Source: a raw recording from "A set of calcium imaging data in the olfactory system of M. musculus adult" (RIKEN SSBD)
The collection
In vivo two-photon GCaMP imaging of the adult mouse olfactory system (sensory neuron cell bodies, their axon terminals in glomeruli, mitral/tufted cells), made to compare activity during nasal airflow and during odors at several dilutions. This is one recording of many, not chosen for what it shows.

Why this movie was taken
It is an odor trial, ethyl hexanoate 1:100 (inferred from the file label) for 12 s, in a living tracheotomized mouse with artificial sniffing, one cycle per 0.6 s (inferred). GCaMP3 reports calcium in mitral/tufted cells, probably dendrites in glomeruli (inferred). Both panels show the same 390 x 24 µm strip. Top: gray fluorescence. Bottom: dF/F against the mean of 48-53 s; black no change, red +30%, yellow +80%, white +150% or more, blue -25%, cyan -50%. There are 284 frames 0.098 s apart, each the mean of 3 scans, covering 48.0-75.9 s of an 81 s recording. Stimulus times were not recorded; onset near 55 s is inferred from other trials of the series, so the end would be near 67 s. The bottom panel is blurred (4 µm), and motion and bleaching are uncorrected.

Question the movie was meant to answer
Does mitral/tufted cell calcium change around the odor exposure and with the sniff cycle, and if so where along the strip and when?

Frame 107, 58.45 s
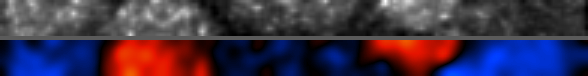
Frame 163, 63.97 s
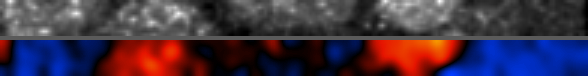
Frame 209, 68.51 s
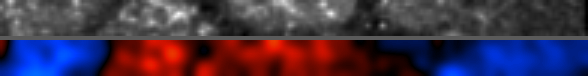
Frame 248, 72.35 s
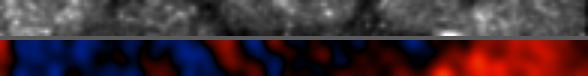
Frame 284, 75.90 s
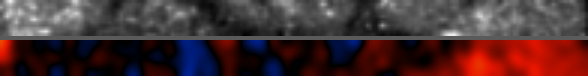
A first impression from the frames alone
Sustained odor suppression turns into an overshoot lasting at least six seconds. Seen: calcium is about 15-20% below baseline from about 57 s, crosses baseline near 69.6 s, then stays about 7-24% above it to the end without clear decay. Known: post-inhibitory rebound in single neurons is usually brief. Inference: a slow off-response, a reset of tonic drive, or recovery of sensory input beyond its earlier level fits better than brief rebound. Repetition in other trials argues against chance drift, but odor-locked movement remains possible.

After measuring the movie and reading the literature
Odor-silenced glomerulus rebounds above baseline for seconds
In one patch of mouse smell-relay cells, a 12-second odor briefly excites and then silences activity, and after the odor ends the signal climbs over about five seconds to a level above where it started and is still raised when the movie stops, in four of four trials of that one patch.

Three tests that the claim needs could not be run: a calcium-insensitive label, a varied odor duration and a recording beyond 76 s. What can be checked holds. The mitral/tufted glomerulus at the far right of the strip ends above its starting level after odor in 4 of 4 trials, all from one mouse and one odor.

Ethyl hexanoate first excites it for about a second, which the reader missed. It then sinks below baseline for the rest of the exposure. After a neighbouring responder switches off at about 67 s it recovers slowly, crosses baseline at 69.1-69.7 s and is 31-44% above it at 73-76 s on the gray scale, about half that on the dF/F panel. It is still rising in trial 18 and flat in trial 20. Lateral motion correction leaves the rise intact in both halves of the glomerulus, and it is the largest of seven regions in every trial.

Several measurements weaken the reading. Other glomeruli also end somewhat raised, most in trial 20, and the dark gap brightens by 12-22% on the gray scale. Part of the rise could therefore be general or out-of-focus light. Sniff-locked amplitude and phase return near baseline, which would suggest added tonic drive rather than stronger responses to each sniff. With proper intervals, however, the amplitude ratio (1.08, 0.93-1.23) excludes simple scaling only on the gray scale, in 2 of 4 trials singly, and pixelwise scaling varies between trials.

Could processing have made it? Averaging three scans, blur and the 48-53 s reference cannot create an upward step in 4/4 trials that both panels show, but unsubtracted offset sets its size, and uncorrected axial movement is not excluded. The excerpt ends before any decay. Resting brightness does not build up across trials, so the rise probably fades, if gain and focus were constant.

The interpretation is partly supported: a slow off-response fits and brief single-cell rebound does not, but the drive's origin is untested. Lingering dilute odor in a glomerulus excited by low and suppressed by high concentration is a rival the reader did not list; the dilution series could test it.

The nearest paper opened, PMC3578271, reports rebound above prestimulus firing in 4 of 7 odor-inhibited juxtaglomerular neurons and rare OFF glomerular regions. What is left as new is a repeatable mitral/tufted rise lasting seconds in one glomerulus. The probable source paper, Iwata et al. 2017, could not be read and may plot it.

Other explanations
Percentages overlap where rivals are sub-causes of a real calcium rise.
1. Odor-locked axial movement or added out-of-focus light (about 15%). For: no structural channel; the dark gap also brightens; trial 18 shifts about 1 native px. Against: lateral correction leaves the rise intact in 4/4; G4 beside R stays near baseline in 3/4. Axial shift is not excluded.
2. Altered nasal airflow or general state change after odor (about 10%). For: other glomeruli also end raised, most clearly in trial 20. Against: R's sniff amplitude and phase are near baseline and R rises most.
3. Residual dilute odor exciting a glomerulus that high concentration suppresses (about 20%). For: R is excited at onset before suppression. Against: G4 is near baseline by 69-70 s, R does not decay, and its phase is the baseline one. Needs the dilution series.
4. Sensory-input recovery beyond its earlier level (about 20%). Untestable here.
5. Brief intrinsic rebound of single cells as the whole cause (under 5%): too slow and too long.
6. Bleaching, pre-odor drift or display scaling (under 3%): the change is upward, both panels agree, baseline is flat.

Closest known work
Nearest: PMC3578271 (opened passages). Odor-inhibited juxtaglomerular neurons in mice; 4 of 7 rebounded above prestimulus firing after odor; 11% of 91 responding glomerular regions were inhibited and 2% gave OFF responses; OFF-cell latency tracked odor duration. Same: suppression then rebound. Differs: interneurons, variable magnitude. Left as new: mitral/tufted signal with excitation, suppression and then a rise still present at least 4-6 s later, repeated 4/4 in one glomerulus.
PMC8059884 (opened passages): suppressive M/T calcium nearly always accompanies reduced glutamate input; no post-odor overshoot in the passages found.
PMC6397952 (opened passages): M/T cells signalling concentration decrements, on single-sniff scale.
PMC3610170 (opened passages): M/T glomerular calcium; apparent offset responses in awake mice tied to sniff bursts. Here sniffing is artificial.
PMC11908152 (opened passages): non-monotonic M/T glomeruli; bears on rival 3.
PMC4585128 (opened passages): reduced glomerular responses after 30 s odor.
PMC4219419, PMC13116878, PMC7335155 (opened): no match for this.
Patterson et al. 2013 (odor afterimage): from memory, cited in PMC8059884; not found, not read.

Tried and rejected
- My first draft said the sniff-amplitude test excludes a gain or focus change. With bootstrap intervals it does not; withdrawn.
- My first draft said general brightening was rejected in three trials. A check shows partial brightening elsewhere, most in trial 20; withdrawn and narrowed to 'R rises most, 4/4'.
- Phase correlation failed on a library argument; replaced by a shift search.
- A 3-SD onset detector failed for R in trial 16 because sniffing inflates baseline SD.
- Two final searches were refused at the limit, so the literature check is incomplete.

